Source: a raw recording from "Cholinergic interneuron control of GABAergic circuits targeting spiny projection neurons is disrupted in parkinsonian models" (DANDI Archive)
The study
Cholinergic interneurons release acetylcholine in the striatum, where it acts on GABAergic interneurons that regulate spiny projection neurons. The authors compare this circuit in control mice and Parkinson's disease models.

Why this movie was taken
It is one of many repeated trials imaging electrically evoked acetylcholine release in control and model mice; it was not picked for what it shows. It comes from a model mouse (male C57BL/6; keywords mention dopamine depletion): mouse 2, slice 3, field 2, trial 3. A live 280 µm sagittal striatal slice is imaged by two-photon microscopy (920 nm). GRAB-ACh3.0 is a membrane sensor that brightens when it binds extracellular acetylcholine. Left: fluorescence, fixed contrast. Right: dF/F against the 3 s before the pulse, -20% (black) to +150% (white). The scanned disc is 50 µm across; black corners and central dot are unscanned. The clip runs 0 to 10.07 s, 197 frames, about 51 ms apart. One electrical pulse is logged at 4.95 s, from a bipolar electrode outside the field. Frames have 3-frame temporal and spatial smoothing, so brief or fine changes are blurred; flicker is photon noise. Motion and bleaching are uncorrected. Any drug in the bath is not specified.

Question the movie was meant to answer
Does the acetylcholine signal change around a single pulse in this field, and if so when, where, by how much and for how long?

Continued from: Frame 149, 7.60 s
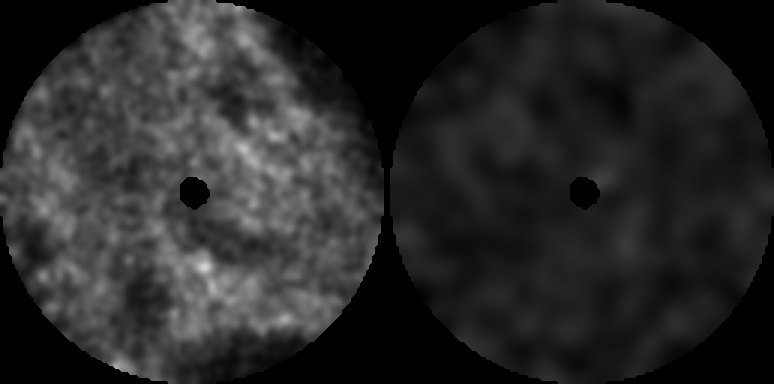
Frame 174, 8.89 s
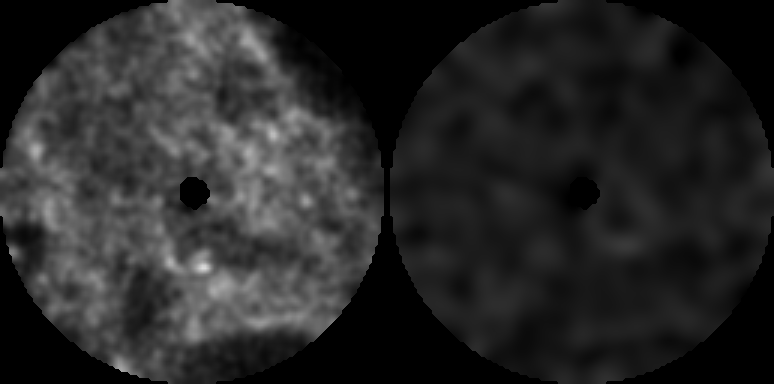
Extracellular acetylcholine remains near its resting level through about 3.9 s after the pulse, with no delayed release or abrupt fall. Mean dF/F lies about a point below zero, in line with the slow slide already present before the pulse, so slight bleaching explains it better than a loss of tone. A brighter spot up and left of the centre at 8.48 s is gone 200 ms later, with no spreading or fading remnant. A dark fringe beside the unscanned centre recurs at 8.48 and 8.89 s but is weak at moments in between, so noise or slight local bleaching is likelier than local loss of acetylcholine.

One pulse has therefore left no visible long-lasting change in the balance between release and breakdown. That does not show that the axons have fully recovered: depleted vesicles or autoreceptor restraint, which in other slices can reduce release to a second pulse, could persist without shifting this baseline. Only a second stimulus would reveal them, and none is logged here.

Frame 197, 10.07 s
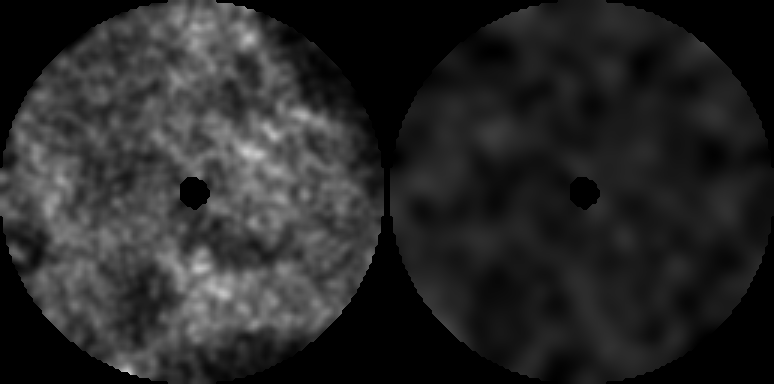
Extracellular acetylcholine remains near its resting level until the recording ends, about 5.1 s after the pulse, with no late release or abrupt shared fall. The field ends nearly two points below zero, the end of a slow slide that began before the pulse and is probably slight bleaching. The stronger mottling in the last frame is probably photon noise, since fewer neighbouring frames are available for averaging at the end. The dark fringe beside the unscanned centre turns slightly bright at 9.30 s and is absent at the end, so noise now explains it better than the local bleaching I suggested.

This field therefore answered one pulse with a single, nearly synchronous rise across the neuropil, peaking within about 100 ms at roughly +50% on average and up to about +80% at the right edge, halving in about 200 ms and nearly gone about a second after the pulse. Many cholinergic axons probably released together, and acetylcholinesterase then cleared the transmitter, probably faster than GRAB-ACh3.0 could report. Whether dopamine depletion changed the response needs control fields; what the GABAergic interneurons did with this acetylcholine was not recorded.

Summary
Sparse striatal cholinergic interneurons supply acetylcholine through dense axons, acetylcholinesterase breaks it down, and GRAB-ACh3.0 on nearby membranes reports what is outside the cells. From 0 to about 4.8 s no release event rose above photon noise; the field only slid down by three to four points, probably slight bleaching that continued to the end. Around the pulse logged at 4.95 s, acetylcholine rose across nearly the whole neuropil within a few frames, so many axons probably released almost together, driven directly or through synaptic inputs. The sensor peaked at about 4.98 to 5.04 s and then dimmed in place, without a travelling front, close to a single exponential with a time constant near 0.3 s. It had lost half its peak by about 5.24 s, was about 8% above baseline at 5.60 s and 3 to 4% at 5.86 s, and was within about a point by 6.32 s. Enzymatic breakdown and sensor unbinding probably share this fall: in striatal slices, blocking acetylcholinesterase lengthens the GRAB-ACh half-life (PMC13449880). Free acetylcholine was probably raised more briefly. No second release, rebound or shared dip appeared up to 10.07 s.

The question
Yes. The movie clearly shows one rise tied to the pulse. It first shows faintly at 4.88 s, probably because temporal smoothing pulls in post-pulse signal, and grows through 4.93 and 4.98 s. Other fields of the study, a control included, show the same centre-first onset at the same frame, which points to scan order rather than a central source. The field mean peaks at about +52% at 5.04 s, with the centre near +50 to +54%, the left edge near +58%, the right edge at +75 to +80%, and two weak bands at about +20%. The fall runs from 5.09 s, halves in about 200 ms and is nearly complete about a second after the pulse. Exact onset, true peak and free-acetylcholine duration are only partly answered. One trial of one field cannot show any effect of dopamine depletion.

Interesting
1. The right-edge neuropil rose highest and stayed several points above the field until about 6.3 s. Its resting glow is near average and its absolute brightening is larger too, so a dim baseline does not explain it; denser release sites, more responsive membrane or slightly slower clearance could. It decayed at nearly the field's pace, so amplitude is the main difference. Moderate confidence in the larger rise, low in the slower tail; average the repeated trials, compare normalised decay, then stain for ChAT and acetylcholinesterase.

2. An oblique band of roughly 110 square micrometres up and right of the centre responded weakly, at about +20% against +50%, although much of it glows as brightly as the rest at rest. It may be an expressing cell body or large process whose sensor lies partly inside the cell, or a patch with little release. Moderate confidence that it is not just missing sensor; saturate the sensor with acetylcholine and add a structural label.

3. No shared dip or rebound followed the pulse. Cholinergic firing may not have paused, as in parkinsonian mice made dyskinetic with L-DOPA (PMC12187130), or tonic acetylcholine may be too low, or the sensor tail too long, to show it. Moderate confidence in the absence, low in its cause; record firing and block muscarinic receptors to separate autoreceptor restraint from a true pause.

